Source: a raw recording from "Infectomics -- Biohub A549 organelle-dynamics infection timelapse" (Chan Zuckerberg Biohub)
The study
The archive films live A549 human lung adenocarcinoma cells carrying fluorescent organelle reporters, uninfected or infected with a flavivirus, by light-sheet fluorescence and label-free imaging on the Mantis microscope. With this marker there are 30 Zika fields (five wells) and 6 uninfected control fields (one well).

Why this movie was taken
It is one field of that collection, from well A3, Zika virus at MOI 5; it was not chosen for what it shows and may be uneventful. Left: fluorescence, green = TOMM20 (mitochondria), magenta = pAL17 (viral infection reporter). From general knowledge, not the record, flavivirus sensors of this kind are anchored in the endoplasmic reticulum and move into the nucleus once cut by the viral protease. Right: label-free phase of the same field, one plane; not recorded in frame 15. 61 frames, 30 min apart, 5 to 35 h after infection (taking the archive's 'hours post perturbation' as the first frame); 0.227 µm per pixel. Virus was added before filming. Fluorescence is a projection that may not span the full cell depth, shown at gamma 0.7 with fixed contrast; the brightest parts can saturate. Bleaching, drift and focus are uncorrected.

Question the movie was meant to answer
Over this period, do the mitochondria, the reporter's brightness and location, and the cells' shape and number change, and if so when and in which cells?

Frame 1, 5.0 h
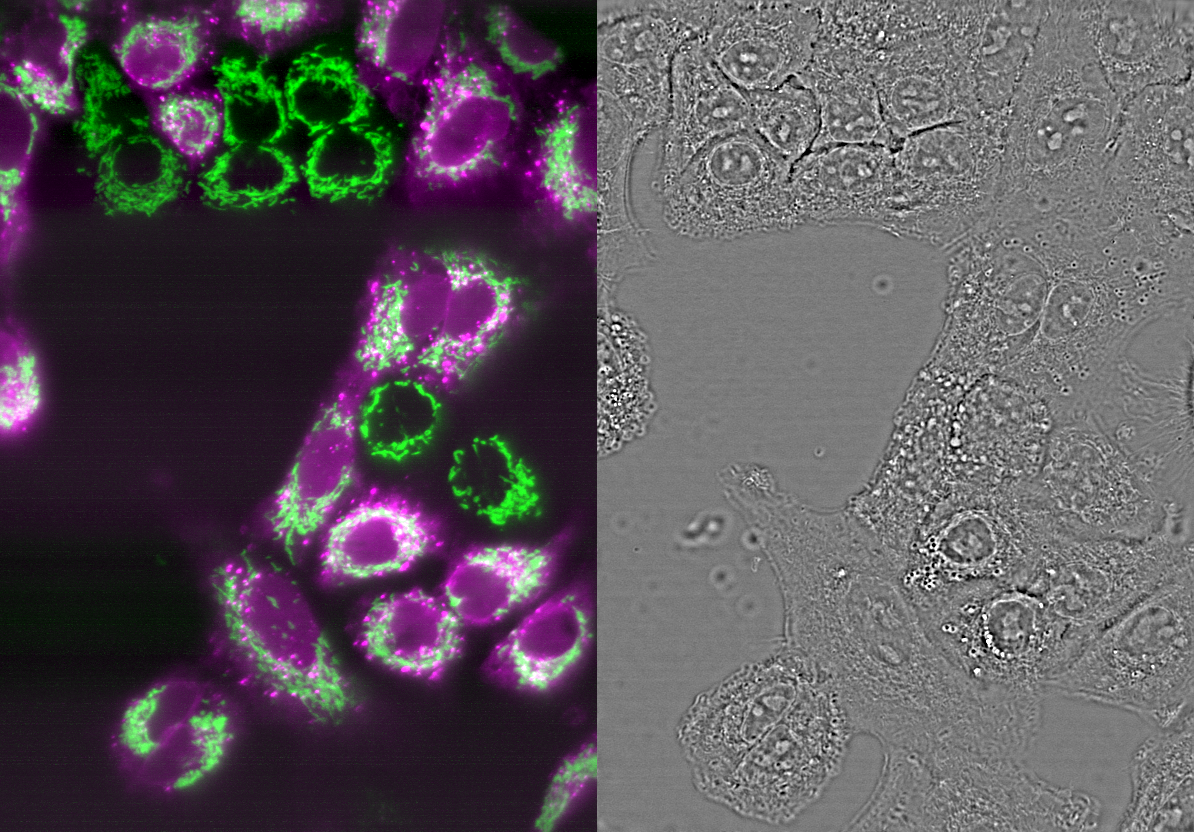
These A549 lung epithelial cells carry TOMM20, a receptor of the mitochondrial outer-membrane import complex, and many also carry pAL17, which reports infection. Zika enters by endocytosis and translates its RNA into a polyprotein at the endoplasmic reticulum, where the viral NS2B-NS3 protease helps cut it. If pAL17 works like similar sensors, that protease would also free it to enter the nucleus. The movie therefore asks when infection becomes detectable in each cell, and whether mitochondria and cell survival change with it.

At 5 h the population looks mostly healthy. Cells adhere in spread epithelial patches beside open substrate, with clear nucleoli and distinct borders in phase. Their mitochondria form threads and short tubules packed around the nucleus, with no general collapse. Two cells in the lower cluster have refractile granules or vacuoles around the nucleus; uninfected fields contain such cells too, so this is probably pre-existing variation.

pAL17 expression is mosaic: several cells have TOMM20 but almost no reporter, so they cannot report infection and their darkness does not mean they are uninfected. Expressing cells hold pAL17 in perinuclear cytoplasm and puncta, and more dimly over the nucleus. Uninfected fields show the same dim nuclear signal, so it is baseline leakage or overlying ER in the projection, and infection must be judged from later change within each cell.

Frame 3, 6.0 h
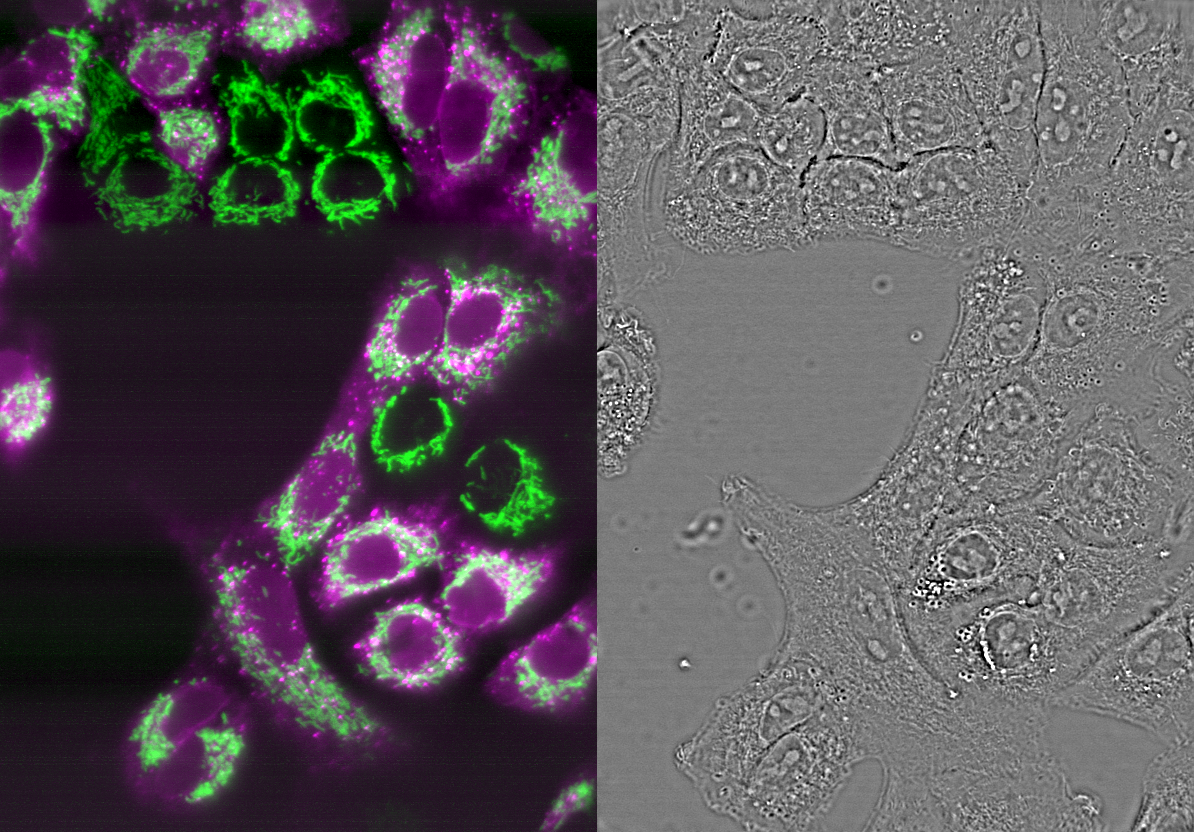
The cells are still remodelling their shape and contacts much as healthy epithelium does, and no cell yet gives a convincing infection signal. The compact lower-left pair of nuclei, either recently divided sisters or one binucleate cell, sits in cytoplasm that spreads from a rounded margin into an angular one, while its neighbour elongates. This probably reflects actin-driven protrusion and adhesion turnover. In the central pAL17-expressing pair, the nuclei move slightly apart and mitochondrial threads now lie along the border between them.

TOMM20 still marks threads and short tubules, which shift position without obvious fragmentation or collapse, as expected of organelles carried along microtubules. Nuclear pAL17 shows no sustained rise over its 5 h level in any cell, supporting the view that it was baseline. Viral protease could already be present below the sensor's detection limit. The two granular cells remain attached and keep their granules, so that state is not rapidly lethal.

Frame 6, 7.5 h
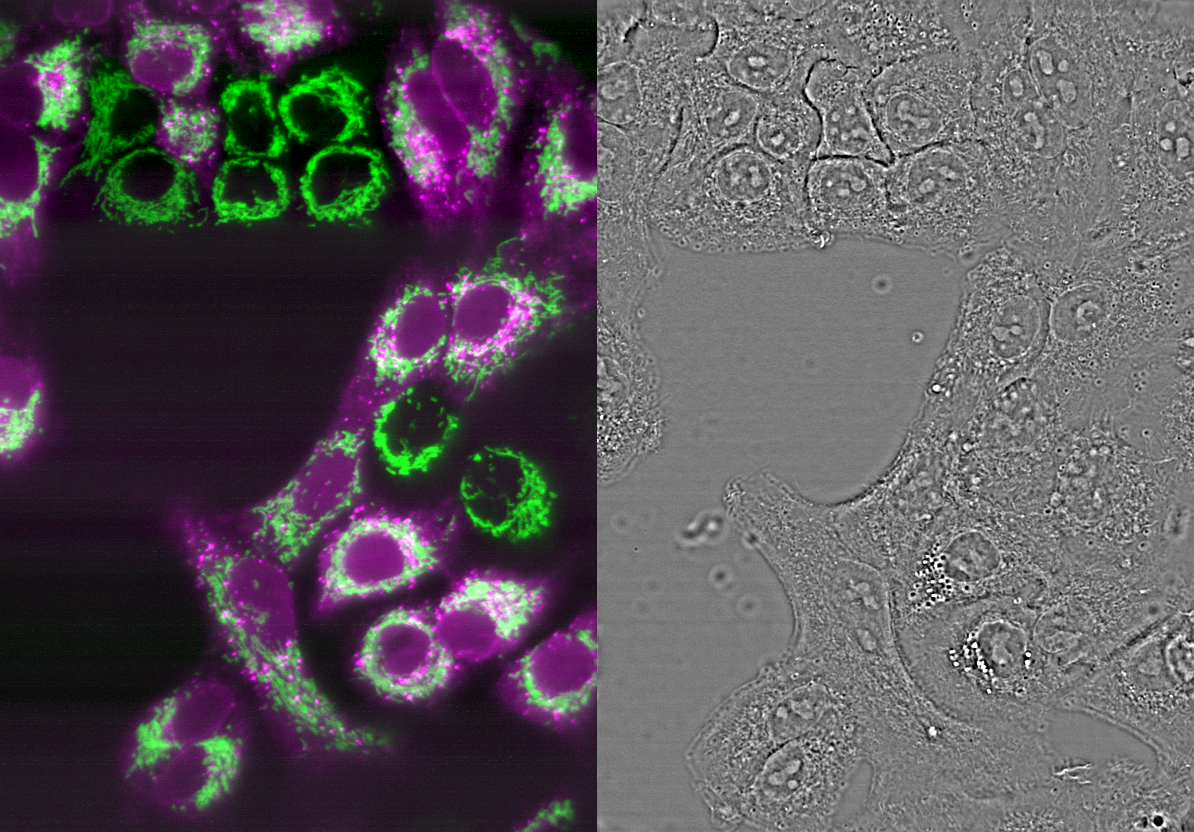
The infection is still silent by these readouts. No pAL17-expressing cell shows a sustained rise in nuclear reporter over its own baseline, and no cell divides or dies. This fits the hours when incoming Zika RNA is being translated and replication sites are being built, though poor entry or too little protease would look the same.

What the cells do show is ordinary motility. The lower-left pair loses its angular corner and spreads again behind a smooth, rounded margin, so its earlier shape change was reversible protrusion and retraction. In the upper patch, a reporter-negative cell narrows between its neighbours, probably as junctional tension shifts. The two nuclei of the large pAL17-positive pair beside it press together, with mitochondria around their outer sides.

TOMM20 threads persist. One reporter-negative cell gathers its mitochondria on one side of the nucleus, more likely through transport along microtubules than through damage. The granular cells stay attached; their granules redistribute without obviously accumulating.

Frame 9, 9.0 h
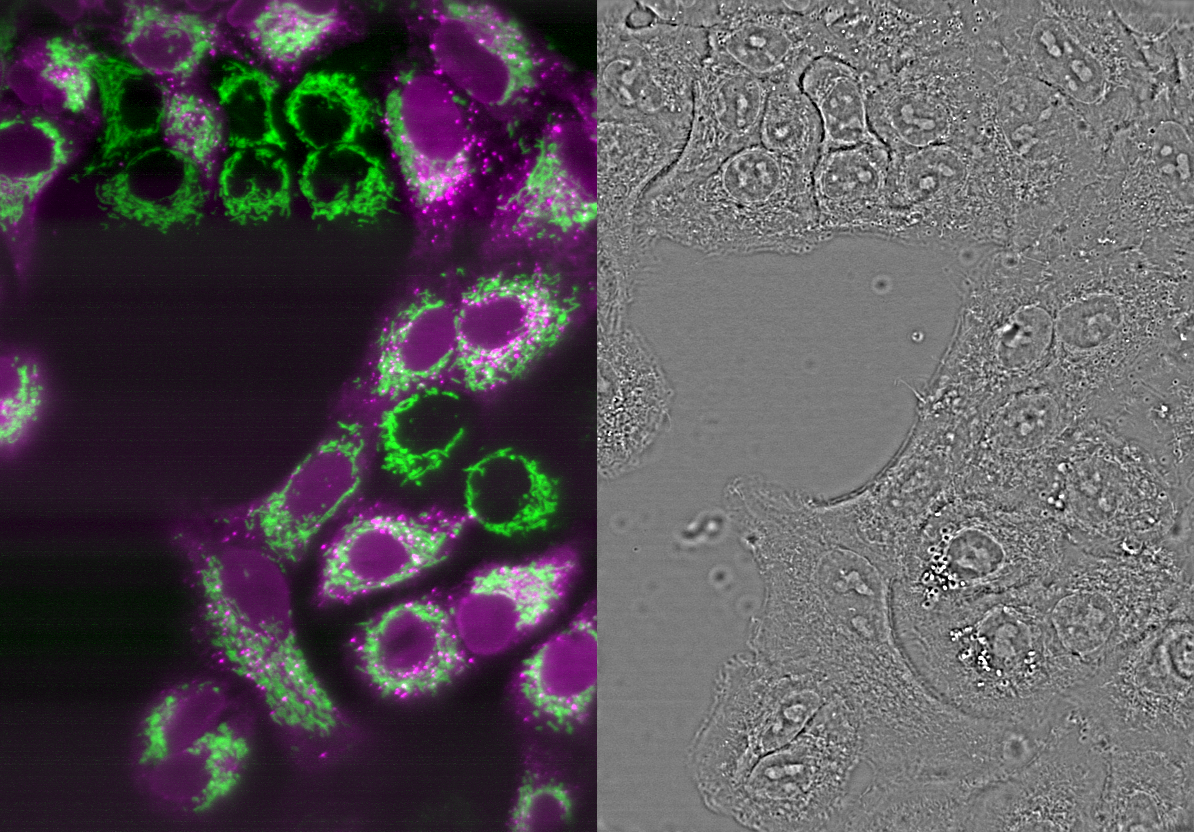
The infection is at the edge of detection while the epithelium rearranges. The large upper pAL17-positive pair, pressed together at 7.5 h, slides past each other and then comes apart, each nucleus keeping its own mitochondria. They are therefore more likely two motile cells than one binucleate cell. Near the lower cluster, the elongated cell draws in its mitochondria-filled tail and advances its free margin, while thin cytoplasm covers bare substrate to its right, probably through actin-driven lamellipodia.

The upper granular cell extends a pointed process toward its reporter-negative neighbour, and mitochondria and pAL17 puncta spread into its base. Its granules persist, so it is stressed at most, not failing. A few refractile granules now stand out around that neighbour, too few to call a spreading response.

TOMM20 threads stay intact. The neighbour's lopsided mitochondria again line more of its nucleus, which favours transport over damage. Nuclear pAL17 creeps up by about a quarter to a third since 7 h in one cell of the separating pair and in the cell at the lower right margin, while the granular cells do not gain. Those nuclei are still no brighter than their cytoplasm, as in uninfected fields, so viral protease activity is possible but not established.

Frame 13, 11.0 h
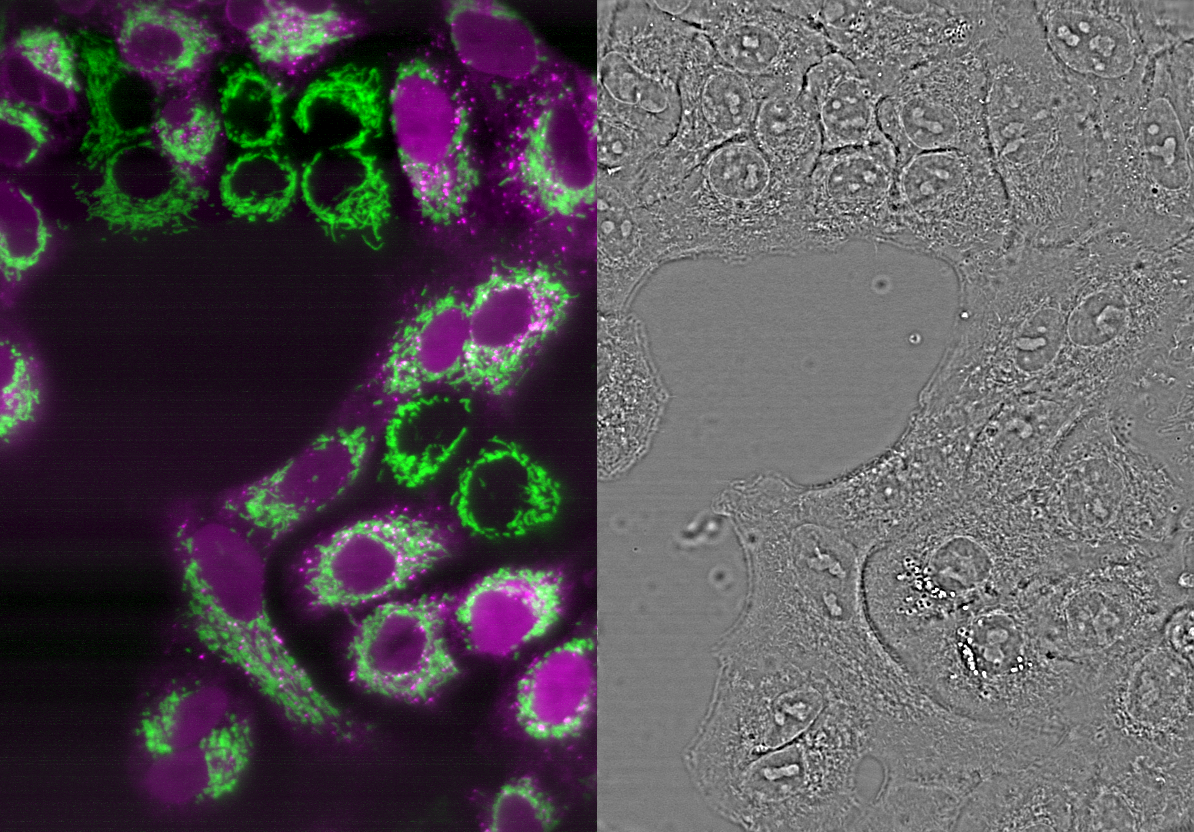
The first infection signal emerges, cell by cell. Nuclear pAL17 climbs in the tall cell beside the reporter-negative patch, the cell right of the granular pair and its neighbour below, and by 11 h each of these nuclei is brighter than its own cytoplasm. The lower-left member of the central touching pair crosses over too, while its upper partner barely changes. Nuclear gain with cytoplasmic loss fits viral protease cutting the sensor free from the ER, although thickening could add to it where cells become more compact. The granular cells' nuclei stay dimmer than their cytoplasm, so granules do not predict reporter activation. TOMM20 threads persist in the brightening cells, so any protease activity has not yet disrupted their networks.

The monolayer still proliferates: at the left edge, a pAL17-expressing cell rounds up on retraction fibres at 9.5 h, and two smaller cells with separate nuclei and mitochondria occupy its place from 10 h. It probably divided, although chromosome separation is not visible. Elsewhere, the upper granular cell withdraws its pointed process, while margins around the open substrate ruffle briefly and smooth, consistent with ongoing actin remodelling.

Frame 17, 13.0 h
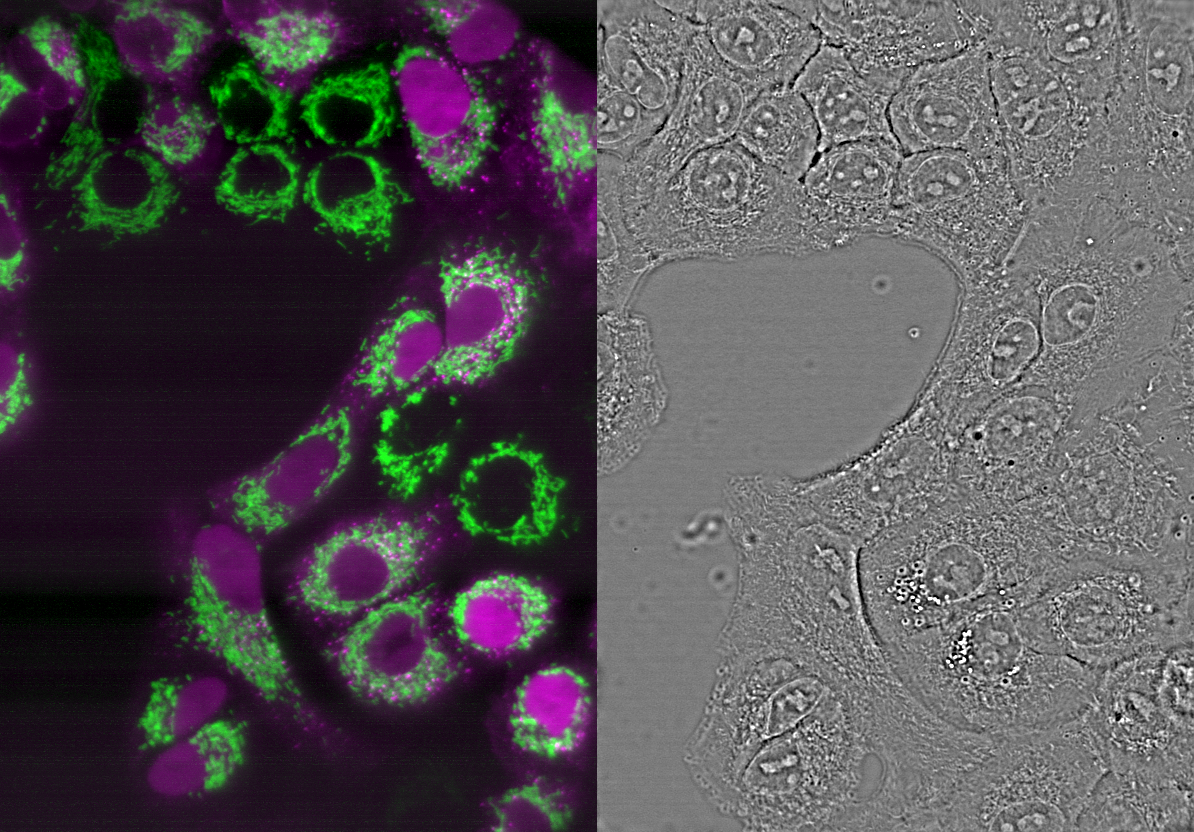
The infected-looking cells keep moving their reporter into the nucleus, and more cells join them. In the tall upper cell, the cell right of the granular pair and its neighbour below, nuclear pAL17 is now two to four times its cytoplasmic level, with cytoplasm thinning to mostly TOMM20. The central pair's lower cell reaches nearly twofold and its upper cell only parity. Dimmer expressers also shift: the elongated cell and the lower-left pair, whose nuclei were darker than or level with their cytoplasm at 9 h, now show them brighter. That exchange favours protease cleavage over thickening, although the cell right of the granular pair also rounds its mitochondrial ring. The granular cells' nuclei remain dim.

TOMM20 threads persist in most cells with bright nuclei. The exception among the other cells is the reporter-negative one below the central pair, whose mitochondria break into short, clumped pieces with wide gaps by 13 h. This may be fission or local stress; without reporter, infection cannot be judged.

The central pair's nuclei separate across a clear gap, and the elongated cell keeps shortening its mitochondria-filled tail, so motility continues. No established cell visibly dies.

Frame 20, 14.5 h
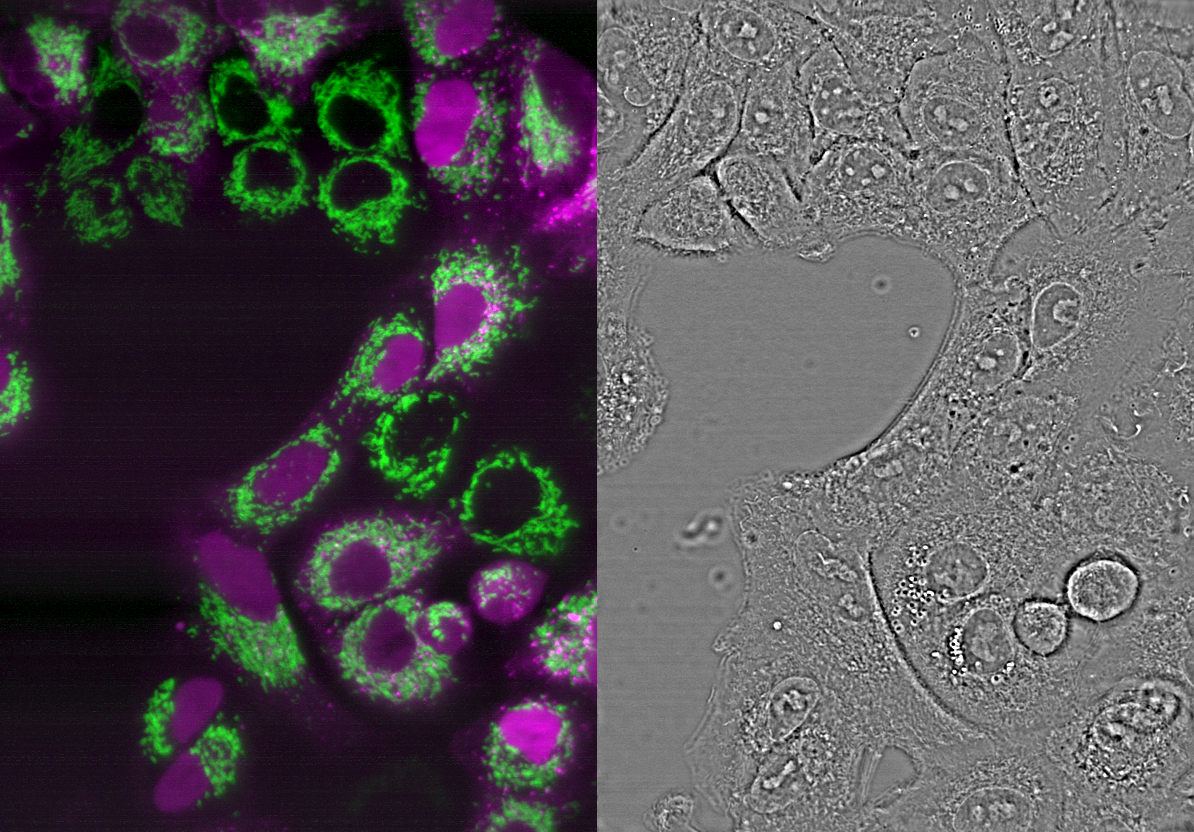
The epithelium is still proliferating, and one suspected infected cell appears to divide. The cell right of the granular pair rounds up at 14 h. Its pAL17 spreads through the whole cell, as expected if the nuclear envelope breaks down. By 14.5 h two unequal, rounded cells touch, each holding mitochondria, probably in late cytokinesis. A reporter-negative cell at the upper-left margin also rounds up at 14 h and is replaced by two spreading daughters, so both go through mitosis in under about 1.5 h.

Half an hour before rounding, the first cell's nuclear pAL17 had fallen by about 40% while its cytoplasmic signal rose slightly. Reporter therefore partly redistributed, perhaps as the nuclear envelope loosened before mitosis; flattening of the nucleus could add to the dimming. Either reading leaves cleavage as the likely source of the earlier build-up. The neighbour below, the tall upper cell and the lower cell of the central pair keep bright nuclei, and the lower-left pair and elongated cell go on shifting reporter from cytoplasm to nucleus.

The cell below the central pair again lines its nucleus with longer mitochondria, so its clumping was reversible, not progressive damage.

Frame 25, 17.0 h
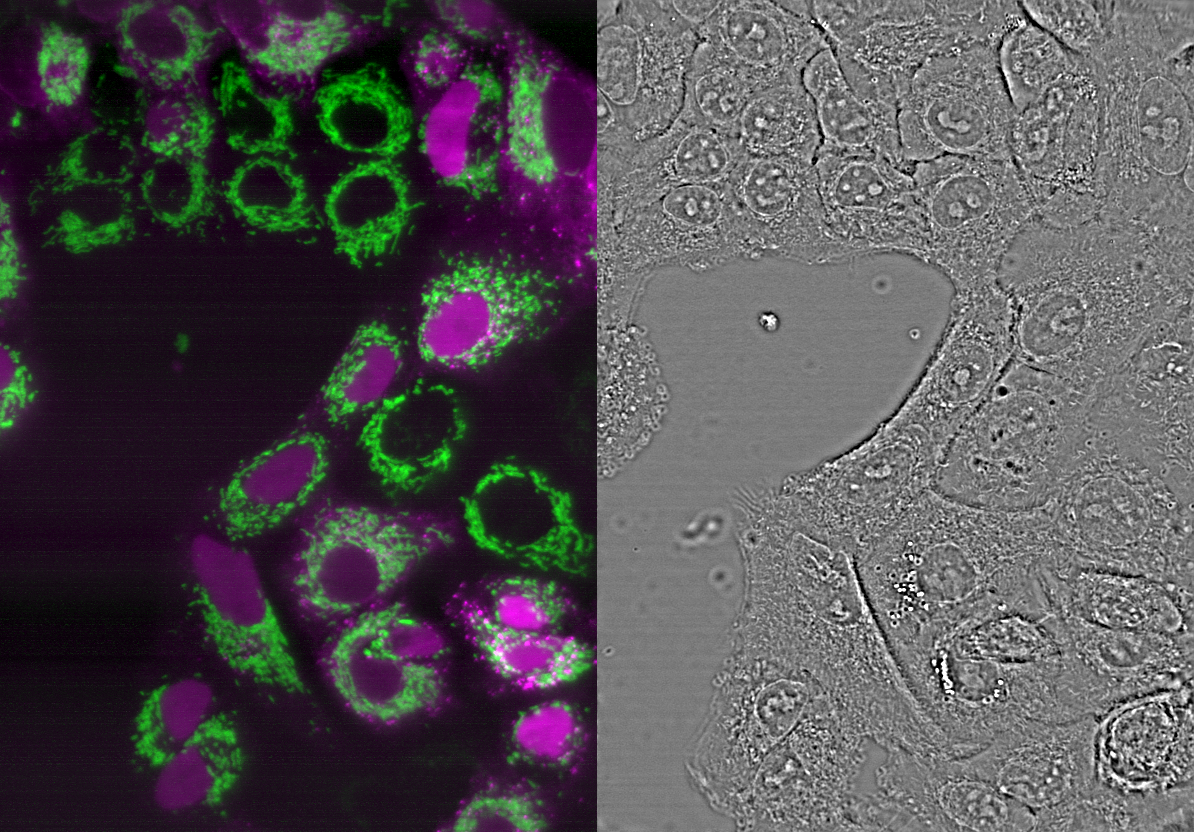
The division inferred at 14.5 h is confirmed: both daughters re-form nuclei filled with pAL17 by 15 h, about twice as bright as their cytoplasm. Already-freed reporter re-entering after mitosis would do this. The smaller daughter spreads against or over the lower granular cell, whose mitochondria bend around it into a C; its nucleus dims as it flattens, partly through thinning. The larger one keeps a bright nucleus beside a strongly pAL17-positive cell that moved in from the right edge. A reporter-negative upper-left cell rounds at 15 h and is probably replaced by two cells by 16 h. A cell with a bright pAL17 nucleus at the upper right margin rounds at 16.5 h with its reporter dispersed, probably in mitosis.

The shift is now widespread. The upper cell of the central pair joins its lower partner, its nuclear pAL17 rising while the cell spreads, and the substrate-edge cell below them, the elongated cell and the lower-left pair all hold two to three times more pAL17 in the nucleus than in thinned cytoplasm.

The bright-nucleus cell at lower right contracts by about 16 h into a rough, refractile body with short, sparse mitochondria. Its pAL17 stays in a discrete nucleus, so this is not typical mitotic rounding; early virus-induced damage is possible. Most other TOMM20 networks stay threadlike.

